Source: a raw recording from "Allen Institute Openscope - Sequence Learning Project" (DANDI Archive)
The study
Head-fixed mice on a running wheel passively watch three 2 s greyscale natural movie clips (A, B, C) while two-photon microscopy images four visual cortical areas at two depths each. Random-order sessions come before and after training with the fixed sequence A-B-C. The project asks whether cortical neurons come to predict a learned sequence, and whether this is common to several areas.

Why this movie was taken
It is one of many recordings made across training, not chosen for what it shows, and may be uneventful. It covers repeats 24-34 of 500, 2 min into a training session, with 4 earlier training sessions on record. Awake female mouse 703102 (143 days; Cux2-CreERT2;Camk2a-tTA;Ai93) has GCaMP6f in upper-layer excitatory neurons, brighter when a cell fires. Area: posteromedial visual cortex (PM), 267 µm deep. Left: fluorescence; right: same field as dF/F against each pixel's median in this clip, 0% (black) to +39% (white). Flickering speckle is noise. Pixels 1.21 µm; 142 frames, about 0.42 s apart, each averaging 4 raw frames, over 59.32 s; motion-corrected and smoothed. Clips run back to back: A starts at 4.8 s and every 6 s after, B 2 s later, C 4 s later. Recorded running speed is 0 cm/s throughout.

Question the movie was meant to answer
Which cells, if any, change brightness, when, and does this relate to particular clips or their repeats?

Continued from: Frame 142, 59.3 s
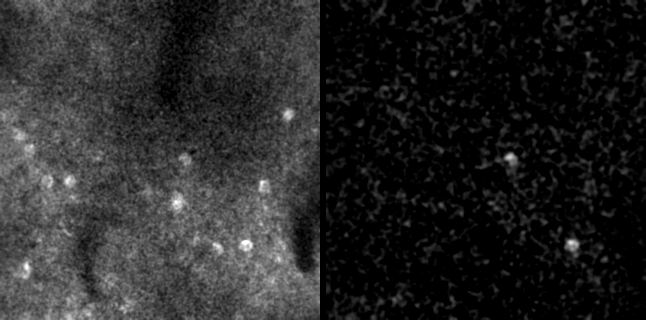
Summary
PM's Cux2-lineage excitatory neurons fire sparsely. Calcium enters during spiking, GCaMP6f brightens, and the signal fades once firing stops. Most bursts are brief and pass from cell to cell while the mouse sits still. One small lower-central soma is the exception: it lights at every change from A to B (first at 0.8 s, last at 54.7 s). Many cells join early in B at 1.3 s but not at 7.2 s. A right-hand neuron fires repeatedly from 20.6 to about 25 s, across C, A and into B. Several cells fire in B at 37.4-38.3 s; one of them, the right member of the close pair, fills its dendrites and declines until mid-A. Resting somata hold their position and brightness, apart from a possible slight focus change around 37.4-38.3 s, so most of these changes are not motion.

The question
Answered for one cell, partly for others. The small soma brightens at all ten A-B transitions, in frames labelled from 0.3 s before to about 0.3 s after B onset, and at no other time; none of 20,000 within-cycle time shuffles matched this. Its rise often precedes B, but each frame averages 0.42 s, so the exact lead is uncertain. A cell at the matching place in this mouse's earlier random-order recording brightens, strongly or weakly, at all five A endings whether B, C or grey follows. It also fires at some other times, and the mouse was running. This favours late-A images over learned anticipation of B.

A soma below the right-hand vessel fires late in A in seven of ten cycles (18.5, 36.2, 42.5 s). The candidate lower-central neuron is clearly up in B in five of ten (1.7, 25.2, 37.4, 43.3 s) but also fires in C. Both links are tentative. The neuropil background also follows the sequence, lowest early in A and higher in mid-B and mid-C, by about 2%. Most other cells show no reliable relation to a clip.

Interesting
1. The boundary soma and the candidate, about 40 µm apart, fire about 0.4 s apart around B onset in some cycles (24.8-25.2, 37.0-37.4, 42.9-43.3 s), but the soma also fires alone (30.7, 48.8 s). They probably prefer successive images. High confidence in the soma's timing, low in any link between them. Test: all 500 repeats at full frame rate, with the same cells in random order and with B omitted.

2. The right pair member's dendrites lit with its soma at 37.9 s but had nearly faded by 38.3 s while the soma stayed saturated. This may reflect back-propagating spikes and faster dendritic calcium clearance. Moderate confidence; focus may contribute slightly. Test: fast volumetric imaging with paired somatic recording.

3. Two tiny spots about 280 µm apart brighten together (8.4-10.5, 32.0, 45.4-46.3 s; correlation 0.88), sometimes with an upper-left neuron. They could be pieces of one axon or dendrite, or separate processes with shared drive. High confidence in the co-activity, low in its cause. Test: trace both in a z-stack.

